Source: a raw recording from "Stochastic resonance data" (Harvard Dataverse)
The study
The authors combine perforated-patch current clamp with calcium imaging in isolated rabbit sinoatrial node (heart pacemaker) cells, injecting sine-wave or noise currents of different amplitudes to examine the role of stochastic resonance.

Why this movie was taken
It is one of forty recordings made with noise current; some may be repeat trials on one cell. No noise is applied for 0-10 s (frames 1-250, the movie's own baseline); white-noise current, listed as 25 pA, is injected through the patch pipette for 10-20 s (frames 251-500). No drug is listed. Top: calcium indicator fluorescence (dye not recorded), grey, fixed contrast. Bottom: the same field as smoothed dF/F, black 0 to white 1.44, relative to each pixel's slowly varying 25th percentile; movement or focus shifts also show here. 500 frames, 40 ms each, 0-20 s, the whole recording; each averages 16 camera frames (400 per second, inferred from the voltage trace), binned 2x2. Pixel size unknown; voltage not shown. Other cells or debris may be in view, and nothing is labelled. Brightness is not comparable between movies. Straight steps or fine grids in the background are probably camera artefacts; the stack may have been filtered in time.

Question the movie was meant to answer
What does calcium do in the cell without injected noise, and does it differ during the noise current?

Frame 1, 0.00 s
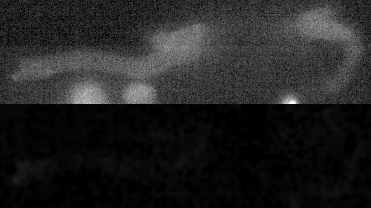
Pacemaker cells of the sinoatrial node fire without any outside trigger, and in other work this rhythm comes from two coupled oscillators. At the surface membrane, HCN and calcium channels drive a slow diastolic depolarization. Inside, the sarcoplasmic reticulum leaks local calcium releases through ryanodine receptors, and sodium-calcium exchange turns these into inward current that helps bring the membrane to threshold. Each action potential then opens L-type channels and triggers a cell-wide calcium transient, which SERCA and the exchanger clear. Many isolated node cells, however, stay dormant (PMC8997967) and may produce only small local releases that never reach threshold. Noise current could lift such subthreshold activity over threshold, which is the stochastic resonance being tested; the first 10 s show the cell on its own.

Here a long, thin, slightly bent cell that widens at one end is probably the patched cell. A hooked body lies beyond it, across a dim out-of-focus band, and could be a second cell or a folded part of the same one; the round bright bodies may be rounded-up cells or debris. Calcium is near its resting level: dF/F is almost zero throughout, with only a trace of elevation at the long cell's narrow end. That trace could be a weak local release or the tail of an earlier one, but one frame cannot tell a dormant cell from one between beats.

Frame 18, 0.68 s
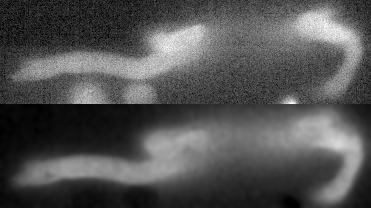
The cell is firing on its own, so the dormant reading can be dropped. Without noise it produces one full calcium transient and starts a second about 0.48 s later, near 2 beats per second. Calcium peaks around 0.24 s, when the narrow end pulls inward, so the cell contracts and part of the dF/F pattern is movement. Calcium then falls to near rest within about 0.2 s, as expected for SERCA uptake plus extrusion by the exchanger. The narrow end keeps a faint trace last, so the trace at 0.00 s was probably the previous beat's tail.

Small patches precede both beats by one frame. At 0.16 s two compact rises of nearly 20% stand alone, in the hook's near arm and in the shaft toward the narrow end, with the tip still extended. At 0.64 s patches rise in the widened end and again at that shaft site. They are probably late-diastolic local releases through ryanodine receptors, though the uneven onset of the triggered transient is not excluded at 40 ms per frame.

The hook rises in step with the shaft, as does the blurred band between, suggesting one out-of-focus cell or coupled cells. The round bodies show no transient of their own.

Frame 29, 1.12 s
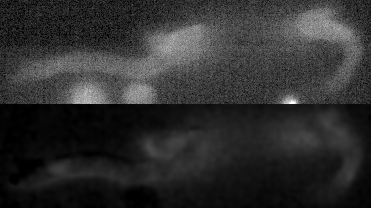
The cell completes its second unprompted beat and by 1.12 s is into a third, so the rhythm near 2 per second continues without noise. Calcium stays high for at least one frame after 0.68 s, drops steeply between 0.76 and 0.84 s, and is almost at rest by 0.96 s, probably as SERCA and the exchanger outpace release once the ryanodine receptors close. The narrow end again clears last, supporting the tail reading of the first frame.

At 1.04 s, late in diastole, only faint specks on the shaft and a dim blur in the band toward the hook stand out. They are too close to noise to call local releases.

At 1.12 s calcium is modestly raised in shaft, widened end, band and hook together, one frame after near-rest, so this is the upstroke of the third transient. Its simultaneous start favours one electrically continuous unit, with L-type channels opening in all parts nearly together. The narrow end is already beginning to blur, so some of the patchiness may be movement, probably because contraction starts while calcium is still climbing.

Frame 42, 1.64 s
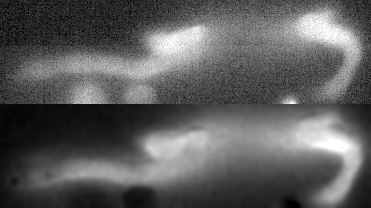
The cell completes its third unprompted beat and reaches the high phase of a fourth by 1.64 s. The two upstrokes are 0.48 s apart, so the unaided rhythm holds near 2 per second. Calcium peaks near 1.16 s and is already falling by 1.20 s. Most of the rise is gone by 1.28 s and nearly all by 1.36 s, consistent with release ending while SERCA and the exchanger clear calcium.

At 1.52 s a compact rise of about 20% appears alone in the shaft toward the narrow end, three frames after the cell reached rest, and it has faded to less than half by 1.56 s. It sits where patches preceded both earlier beats, at 0.16 and 0.64 s. A triggered transient would have kept rising, so this is probably a spontaneous release from ryanodine receptors at a preferred site. It ends before the upstroke, and its exchanger current could still have helped the membrane toward threshold.

At 1.60 s the band leads the new beat, and by 1.64 s shaft, widened end, band and hook are all high together, again as one electrical unit. The narrow end has blurred with contraction, and the hook's very bright inner bend may be partly movement.

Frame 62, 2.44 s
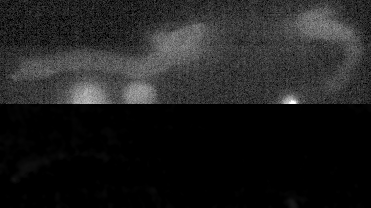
The cell clears its fourth beat, fires a complete fifth one, and is back in early diastole at 2.44 s. The roughly 0.5 s spacing therefore still holds without noise.

Calcium is at rest by 1.96 s, with only a dim rise of about 10% in the band near the hook at 1.96-2.00 s. By 2.08 s faint streaks follow the shaft and the widened end. A similar band blur came late in diastole at 1.04 s, so weak local releases are possible, but the signal is diffuse and the streak along the shaft could be slight movement.

All regions are high together at 2.16 s. Calcium is already falling at 2.20 s, while the tip of the narrow end is still withdrawn, as expected if contraction lags calcium. By 2.24 s the tip has re-extended, and shaft, widened end and the hook's near arm have all dropped to roughly two fifths of their peaks, so clearance runs at a similar pace in each. The hook's thin far arm is a little lower, which could mean slightly faster removal in a thinner part. Little remains by 2.32 s, and the last trace is again at the narrow end, perhaps reflecting slower local SERCA or exchanger removal.

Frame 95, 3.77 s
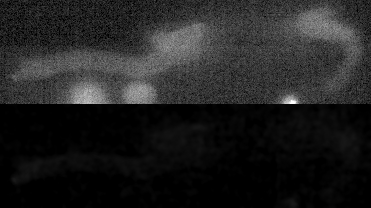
The cell is still pacing itself without noise, slightly faster than before. Its upstrokes in this stretch are 0.48, 0.47 and then 0.45 s apart, so the clock drifts by a few per cent on its own. Calcium returns fully to rest between beats, with no sign of build-up.

In the latest beat, calcium goes from rest at 3.45 s to high in shaft, widened end, band and hook by 3.53 s, as expected when an action potential triggers release everywhere. The narrow tip is still extended then and has pulled in by 3.61 s, so contraction lags calcium. The hook's bright inner bend now lies beside a dark outer rim, supporting movement there. By 3.65 s the tip has re-extended, and every part is falling in parallel.

Diastole looks quiet from 3.37 to 3.45 s, but at 3.49 s small patches appear in the hook's near arm, its far arm and the widened end, each up 10 to 20%. They could be final-moment local releases or the first edge of the triggered transient; coming one frame before the upstroke, they do not separate the two.

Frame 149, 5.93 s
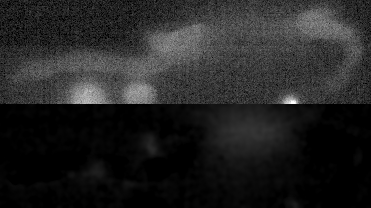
The cell releases calcium locally before full beats while it paces itself without noise. At 3.97 s the hook's near arm alone rises by about a third, in a compact patch, while the rest is almost silent and the tip extended; the upstroke follows one frame later. From 5.33 s the same site is up by about a quarter, three frames or more before general release begins at about 5.45-5.49 s, and the neighbouring band brightens as the arm fades. A triggered transient would not wait that long, so this is good evidence for spontaneous ryanodine-receptor release, perhaps spreading into the band. Exchanger current from it could hasten threshold.

The beats here come 0.47 to 0.51 s apart. Calcium peaks near 5.53 s, falls by more than half by 5.61 s and is at rest by 5.77 s, so clearance remains brisk.

At 5.93 s the out-of-focus band rises by about 40% while the hook stays at rest. The tip has begun to blur and the widened end to shift, which could create the spot on its border. Calcium is already up in the band, so an early contraction there may be tugging on the cell, and contraction need not precede calcium.

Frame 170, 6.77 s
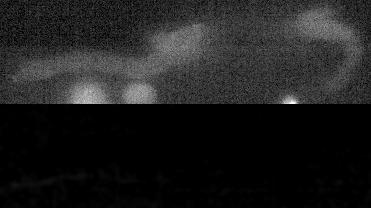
The cell is still pacing itself without noise. Its resting state at 6.77 s matches 6.29 s, and its high-calcium phase at 6.49 s falls two 0.48 s periods after the one at 5.53 s, so neither the rhythm nor the clearance shows drift. Calcium is high in every part at 6.49 s, has fallen well below that by 6.57 s and is nearly at rest by 6.65 s, presumably through SERCA uptake and exchanger extrusion.

At 6.41 s the out-of-focus band brightens again, more weakly than at 5.93 s, one period earlier, and the hook's near arm rises with it by about a fifth. The narrow tip has not yet withdrawn, so movement alone is an unlikely cause. Recurrence at this phase makes random noise unlikely too, but late-diastolic release and the first edge of the triggered transient both remain possible. The tip blurs from 6.45 s and re-extends by 6.57 s.

The last trace at that end is a thin line along the shaft's edge, so slow mechanical relaxation may explain it better than the slower local calcium removal I suggested.

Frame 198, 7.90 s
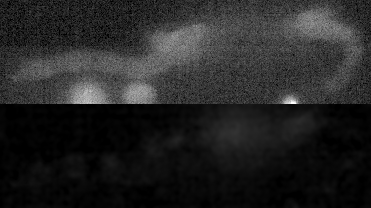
The cell is still its own pacemaker: it completes another unprompted beat and is at the threshold of the next at 7.90 s. Successive upstrokes are 0.48 to 0.50 s apart, so the rhythm remains steady. Calcium is modestly up in the shaft, widened end, band and hook at 7.41 s, peaks at 7.45 s, falls steeply by 7.62 s and is at rest by 7.78 s, consistent with SERCA and the exchanger working as before. The tip is still largely extended at 7.41 s and pulls in only from 7.45 s, so contraction lags calcium here.

At 7.82 s, one frame after full rest, a compact rise of nearly a quarter appears alone in the shaft toward the narrow end, at the site that was active at 1.52 s. It fades by 7.86 s, leaving a thin edge line that may be slight movement. A patch that rises and ends about 0.1 s before the upstroke is probably a spontaneous ryanodine-receptor release. By 7.90 s the band leads, with the hook's near arm joining it. That could be a second early site or the first edge of the triggered onset.

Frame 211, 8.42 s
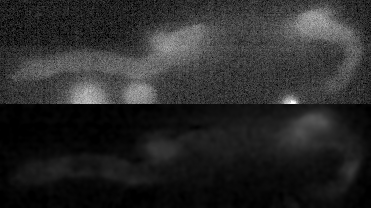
The cell completes another unprompted beat and starts the next by 8.42 s, about two cycles after the similar onset at 7.41 s, so its own pacing stays near 2 per second. Calcium is high everywhere at 7.98 s, with the tip pulled in, has fallen by more than half by 8.06 s and is at rest by 8.26 s, probably through the same SERCA and exchanger clearance.

Local releases build up before the new beat. At 8.34 s a compact, round rise of about 20% appears inside the widened end while the rest is silent and the tip remains extended. At 8.38 s it weakens, while patches of 25 to 30% appear in the hook's near arm and in the shaft toward the narrow end, both sites that were active before earlier beats. Late-diastolic releases through ryanodine receptors explain this sequence best, and their summed exchanger current could help the membrane to threshold.

By 8.42 s calcium is up in every part, at similar low levels in shaft, widened end and band, and still strongest in the hook's near arm. The beat thus starts with the arm ahead, without showing which site, if any, triggered it.

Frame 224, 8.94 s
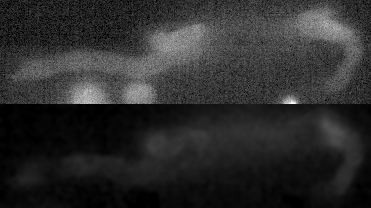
The cell completes another unprompted beat and enters the next at 8.94 s, about 0.52 s after the similar stage at 8.42 s, so its own clock still runs near 2 per second. Calcium is high in every part at 8.50 s with the narrow tip pulled in, falls steeply by 8.58 s and is at rest by 8.78 s, so clearance is unchanged.

At 8.86 s three separate patches appear, in the shaft near the narrow end (up about 30%), the widened end (about 20%) and, faintest, the hook's near arm, while the tip stays extended. One frame later the first two have fallen by more than half and a new patch of about 20% has appeared in the hook's far arm. Patches that come and go at separate sites, before any general rise, are what spontaneous ryanodine-receptor releases should look like; movement or the uneven start of one triggered transient would not produce them easily.

By 8.94 s calcium is modestly up in all parts. The earlier sites are no brighter than their neighbours, so the beat does not visibly spread outward from them.

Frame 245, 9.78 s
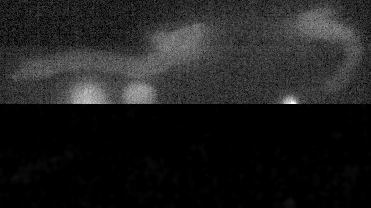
The cell has fired another full beat on its own and is resting again at 9.78 s. Its upstroke comes about 0.49 s after the one at 8.94 s, so the pacemaker keeps its rhythm of roughly 2 beats per second close to the end of the noise-free period, though the latest cycles, 0.49 to 0.52 s, run slightly longer than the first ones. Calcium rises everywhere by 9.46 s, peaks at 9.50 s, is already falling at 9.54 s with the tip still pulled in, and is nearly gone by 9.70 s, probably through the same SERCA and exchanger removal. The resting level shows no build-up.

Just before this beat, at 9.42 s, the band rises by more than a quarter and parts of the hook brighten faintly, but the arc at the widened end sits on its border, dark strips flank the shaft and the tip has blurred. The band's rise is probably calcium, while the edge signs point to movement, perhaps from that out-of-focus region contracting first. Local release and early triggered onset in the band cannot be told apart here. The compact patches at 8.34 and 8.86 s remain better candidates for local release.

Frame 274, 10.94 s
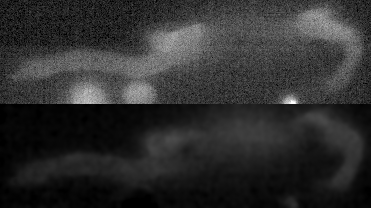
The noise current has now been on for nearly a second, and the cell still beats at its own pace. The three upstrokes since 9.9 s are 0.50 and 0.51 s apart, like the last cycles without noise. The cell already crosses threshold unaided, so noise has no silent state to rescue. Membrane capacitance probably also filters out much of its fast component, though small timing shifts could be missed.

At 10.38 s the hook's near arm alone rises by about a third, in a compact patch two frames before the general upstroke, and at 10.42 s calcium is also up in the neighbouring band. This is probably a spontaneous ryanodine-receptor release, but the same arm released as strongly at 3.97 s without noise, so nothing ties it to the current. At 10.90 s a smaller patch appears in the hook's far arm just before the next rise.

Calcium is highest at 10.50 s, falls by more than half by 10.58 s and is nearly gone by 10.70 s, so SERCA and exchanger clearance looks unaltered. The narrow tip is still largely extended at 10.46 s and pulls in by 10.50 s, again favouring contraction after calcium.

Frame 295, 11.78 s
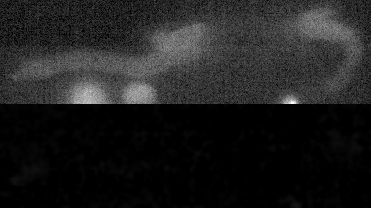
The cell stays paced by its own clock while the noise current flows. Its next general calcium rise, at 11.46 s, comes about 0.52 s after the similar stage at 10.94 s. Intervals that long already occurred before the noise, and the preceding cycle was only about 0.01 s shorter, so this is not evidence of a noise effect.

Diastole is quiet at 11.38 s. At 11.42 s the out-of-focus band alone brightens diffusely by just over a tenth, and one frame later shaft, widened end and hook join it. The narrow tip is still extended at 11.42 s, so visible contraction does not explain this lead, unlike at 9.42 s. A locally early release site, or earlier triggered release in that region, is plausible; its blur prevents choosing.

Calcium is high everywhere at 11.54 s with the tip pulled in, falls by more than half by 11.62 s and is at rest by 11.78 s apart from a trace at the narrow end. SERCA and exchanger removal therefore appears unchanged.

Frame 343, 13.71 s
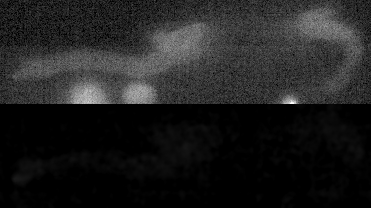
During late diastole, part of the cell probably releases calcium locally before the next full beat. At 13.35 s a compact rise of about 15% appears where the hook's near arm meets the out-of-focus band, while the rest is silent and the narrow tip stays extended. By 13.39 s that site has faded and only a weak, diffuse glow remains in the adjoining band, which grows at 13.43 s. The start of a triggered transient should keep rising, so spontaneous ryanodine-receptor release is the likelier reading. The shift into the band could be a short wavelet or a second release. Before an earlier beat, at 12.46 s, patches in the widened end, the shaft and the hook's near arm rise with the band. Such patches occurred without noise too, so nothing ties them to the current.

Calcium is then high in every part by 13.47 s, still raised at 13.55 s with the tip pulled in, and mostly cleared by 13.63 s. The cycles here last 0.49, 0.52, 0.50 and then 0.46 s. All lie within the baseline range, and clearance resembles baseline too.

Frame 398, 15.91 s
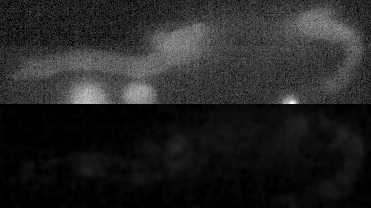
The hook's near arm now leads beat after beat. It rises by about a quarter at 13.87 s, one frame before the upstroke. It then releases alone at 14.23-14.27 s, in a compact patch that has faded by 14.31 s, before the cell fires at about 14.37 s. A small patch appears in the far arm at 14.83 s, the near arm rises by 40% at 14.91 s, and at 15.43 s arm and bend rise by up to half, while shaft and widened end show only thin edge lines and spots. An action potential should reach all coupled parts within milliseconds, so ryanodine-receptor release or a short wave is likely, and its exchanger current could hasten threshold.

The rhythm has become less even. Cycles last 0.44, 0.48, 0.56, 0.52 and then 0.48 s, the first shorter and the third longer than any seen without noise. Noise current nudging the membrane near threshold could do this, and so could variable timing of local releases, which varies cycle length without any noise in other work (PMC3695077). Calcium falls steeply by 15.63 s and is at rest by 15.79 s, so clearance still matches baseline. At 15.91 s the next rise begins faintly everywhere.

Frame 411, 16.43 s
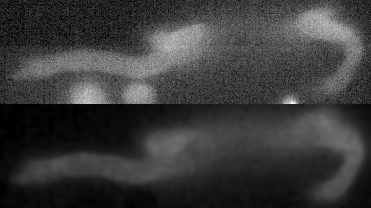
The cell completes another beat during the noise and, by 16.43 s, is into the next with all its parts rising together. The frame at 16.35 s is silent, but at 16.39 s the hook's near arm again leads with a compact rise of about a fifth while shaft and widened end are still near rest. It resembles the lead at 15.43 s but is weaker, so local ryanodine-receptor release there, or slightly early triggered release, again comes first. One frame later shaft, widened end, band and hook reach similar modest levels, as near-simultaneous L-type channel opening across one electrical unit should produce. The narrow tip is still extended and no dark rims flank the cell, so this is mainly calcium rather than movement.

The faint rise at 15.91 s, which had no strong leading site, grew into a full transient by 15.95 s, and the tip had pulled in by 15.99 s. Most calcium is gone by 16.07 s and rest is reached by 16.27 s, so SERCA and exchanger clearance looks unchanged. This cycle lasts about 0.50 s, close to the late baseline.

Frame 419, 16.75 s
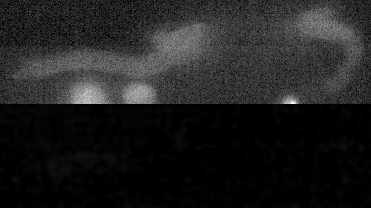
The cell has completed another full beat under the noise current and is back in diastole. The modest rise at 16.43 s became the peak by 16.47 s in all its parts, confirming a triggered transient. Calcium falls by more than half by 16.55 s and is nearly gone by 16.71 s, so removal, probably by SERCA and the exchanger, remains as brisk as in the baseline.

Contraction again trails calcium: shaft calcium is similar at 16.43 and 16.55 s, yet the narrow tip is extended on the rise and still withdrawn on the fall, probably because the myofilaments take time to activate and relax. The tip has re-extended by 16.59 s, while a faint, broad trace persists in the nearby shaft to 16.75 s. That makes slow mechanical relaxation, which I favoured at 6.77 s, less likely here and revives slower local calcium removal, though the trace is barely above background. No separate local release appears during the decline.

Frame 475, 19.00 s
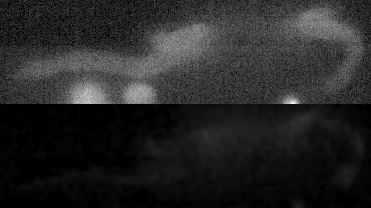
The cell keeps firing under the noise current, but its cycles are uneven. The beat after 16.43 s comes 0.58 s later, the longest interval so far and longer than any without noise, followed by 0.53, 0.49, 0.51 and 0.49 s. No beat is dropped. Noise that delays threshold in one cycle could produce this, and so could variable local release. Calcium is high in all parts at 18.60 s, falls by more than half by 18.68 s and is mostly gone by 18.76 s, so SERCA and exchanger removal looks unchanged.

The hook's near arm releases before several of these beats. It rises by some 40% at 17.52 s and 30% at 18.00 s, one frame ahead of the upstroke, and at 18.40-18.44 s it stands alone in a compact patch that fades by 18.48 s, before the onset at 18.52 s.

The late trace at 18.84 s is strongest as a thin line on the shaft's edge facing the round bodies, which favours slow return of a displaced shaft. At 19.00 s the band and near arm brighten about equally while the shaft shows mainly that edge line. Calcium probably rises first in this part and its contraction tugs the shaft; spontaneous release and triggered onset remain inseparable.

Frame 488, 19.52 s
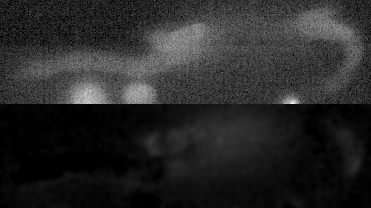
The cell finishes another full beat and begins the next at 19.52 s, about 0.52 s after the similar early stage at 19.00 s, an interval that taken alone also occurred without noise. Calcium is high in all parts at 19.08 s, falls by more than half by 19.16 s and leaves only a shaft trace by 19.36 s, so removal, probably by SERCA and the exchanger, looks unchanged.

At 19.24 s residual signal of similar size remains in the shaft, the widened end and the hook's near arm, and less in the far arm. By 19.32 s only the shaft keeps any, so it clears last, perhaps through slower removal. That remainder then thins to the edge away from the round bodies, opposite to the edge I named at 19.00 s, but still suggesting displacement.

At 19.52 s the out-of-focus band brightens again, by about 40%, while the hook's near arm barely rises, so the leading site has shifted. The shaft darkens beside a line on its edge facing the round bodies, and its tip blurs, so it has probably been tugged sideways by early contraction in the band. The spot at the widened end's border and the crescent on the hook's outer bend may be movement too, not local release.

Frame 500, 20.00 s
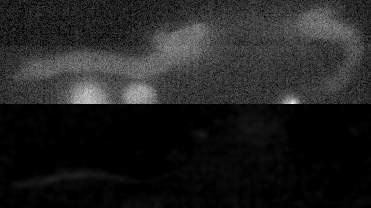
The cell completes one last full beat under the noise current and is late in diastole as the recording ends. The onset at 19.52 s, led by the band, grows into a transient that is high in every part by 19.60 s, strongest in the hook. It falls by more than half by 19.68 s and is close to rest by 19.84 s, presumably through SERCA and the exchanger. By then the hook is at rest while residual signal still fills the shaft's width, which could mean slower removal there. The later line lies only on the edge facing the round bodies, so it is better explained by displacement.

At 20.00 s the band and a speck in the widened end are barely raised, perhaps the next beat starting on schedule, but too weak to call.

Overall, this cell paced itself near 2 per second with and without noise, and its beats needed no rescue from subthreshold silence. What changed was regularity: cycles spanned 0.45 to 0.52 s without noise and 0.44 to 0.58 s during it. The mean lengthened only slightly, from 0.49 to 0.51 s, a drift that had already begun in the baseline.

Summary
This sinoatrial preparation is its own pacemaker. In other work, surface-membrane channels and sarcoplasmic calcium release together bring the membrane to threshold. The action potential then opens L-type channels, ryanodine receptors amplify the entry, and SERCA and sodium-calcium exchange restore rest. The movie shows the calcium and contraction, not the channels.

From the first beat near 0.24 s to the last near 19.6 s there are 40 transients, with no missed beat. Shaft, widened end, band and hook rise within a frame or two of each other, so they are one cell or coupled cells. Calcium is mostly cleared within about 0.2 s of its peak, with no diastolic build-up. The narrow tip usually withdraws after calcium rises.

Compact rises of 15 to 50% precede many beats and recur at the same places: the hook's near arm (3.97, 10.38, 14.27, 15.43 s), the shaft toward the narrow end (1.52, 7.82, 8.86 s) and the widened end (8.34, 8.86 s). Several fade before the beat starts, so they are probably local releases. Edge lines, as at 20.00 s, are better explained by movement.

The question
Partly answered. Without noise the cell already produces regular full transients. They continue during noise in similar form, so noise did not awaken a silent cell.

The rhythm did change. Intervals averaged 0.488 s (standard deviation 0.017, range 0.45-0.52) before noise and 0.505 s (0.033, range 0.44-0.58) during it. The slower mean is probably drift, since the last five baseline intervals already averaged 0.506 s. The doubled spread is harder to dismiss, and two other 25 pA recordings of beating cells (616, 638) also became less regular during noise. But here the unevenness appeared only from about 13.4 s, there is no equally long noise-free control, and one trial cannot assign cause. Transients averaged about 11% smaller during noise, declining throughout, which drift or focus loss could explain. Local releases show no clear difference: the hook's near arm was up in the frame before 10 of 21 baseline upstrokes and 12 of 19 during noise. It was up two or three frames ahead in 1 of 21 and 5 of 19, too few to judge.

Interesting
1. The same few sites release before beats with and without noise, though which one leads varies. Preferred ryanodine-receptor clusters may compete to bring the membrane to threshold. I am fairly confident for the isolated releases, less for those one frame before an upstroke. Most local releases in rabbit node cells last about 44 ms (PMC3695077), so 40 ms frames must miss some. Faster imaging with voltage and a contraction blocker, then ryanodine, would test this.

2. Cycle length becomes uneven during noise while transients stay complete. Noise may shift the moment of threshold, or variable local releases may do so, as they do without noise in other cells (PMC3695077). Confidence is moderate for the change, low for the cause. Repeated noise and sham trials on one cell, lining up voltage, noise current and releases, would separate these.

3. The hook's far arm clears slightly faster than the shaft, while the near arm matches the shaft. Thickness, movement or local SERCA and exchanger activity may differ. Confidence is low. A ratiometric dye with contraction blocked, then SERCA inhibition, would help.

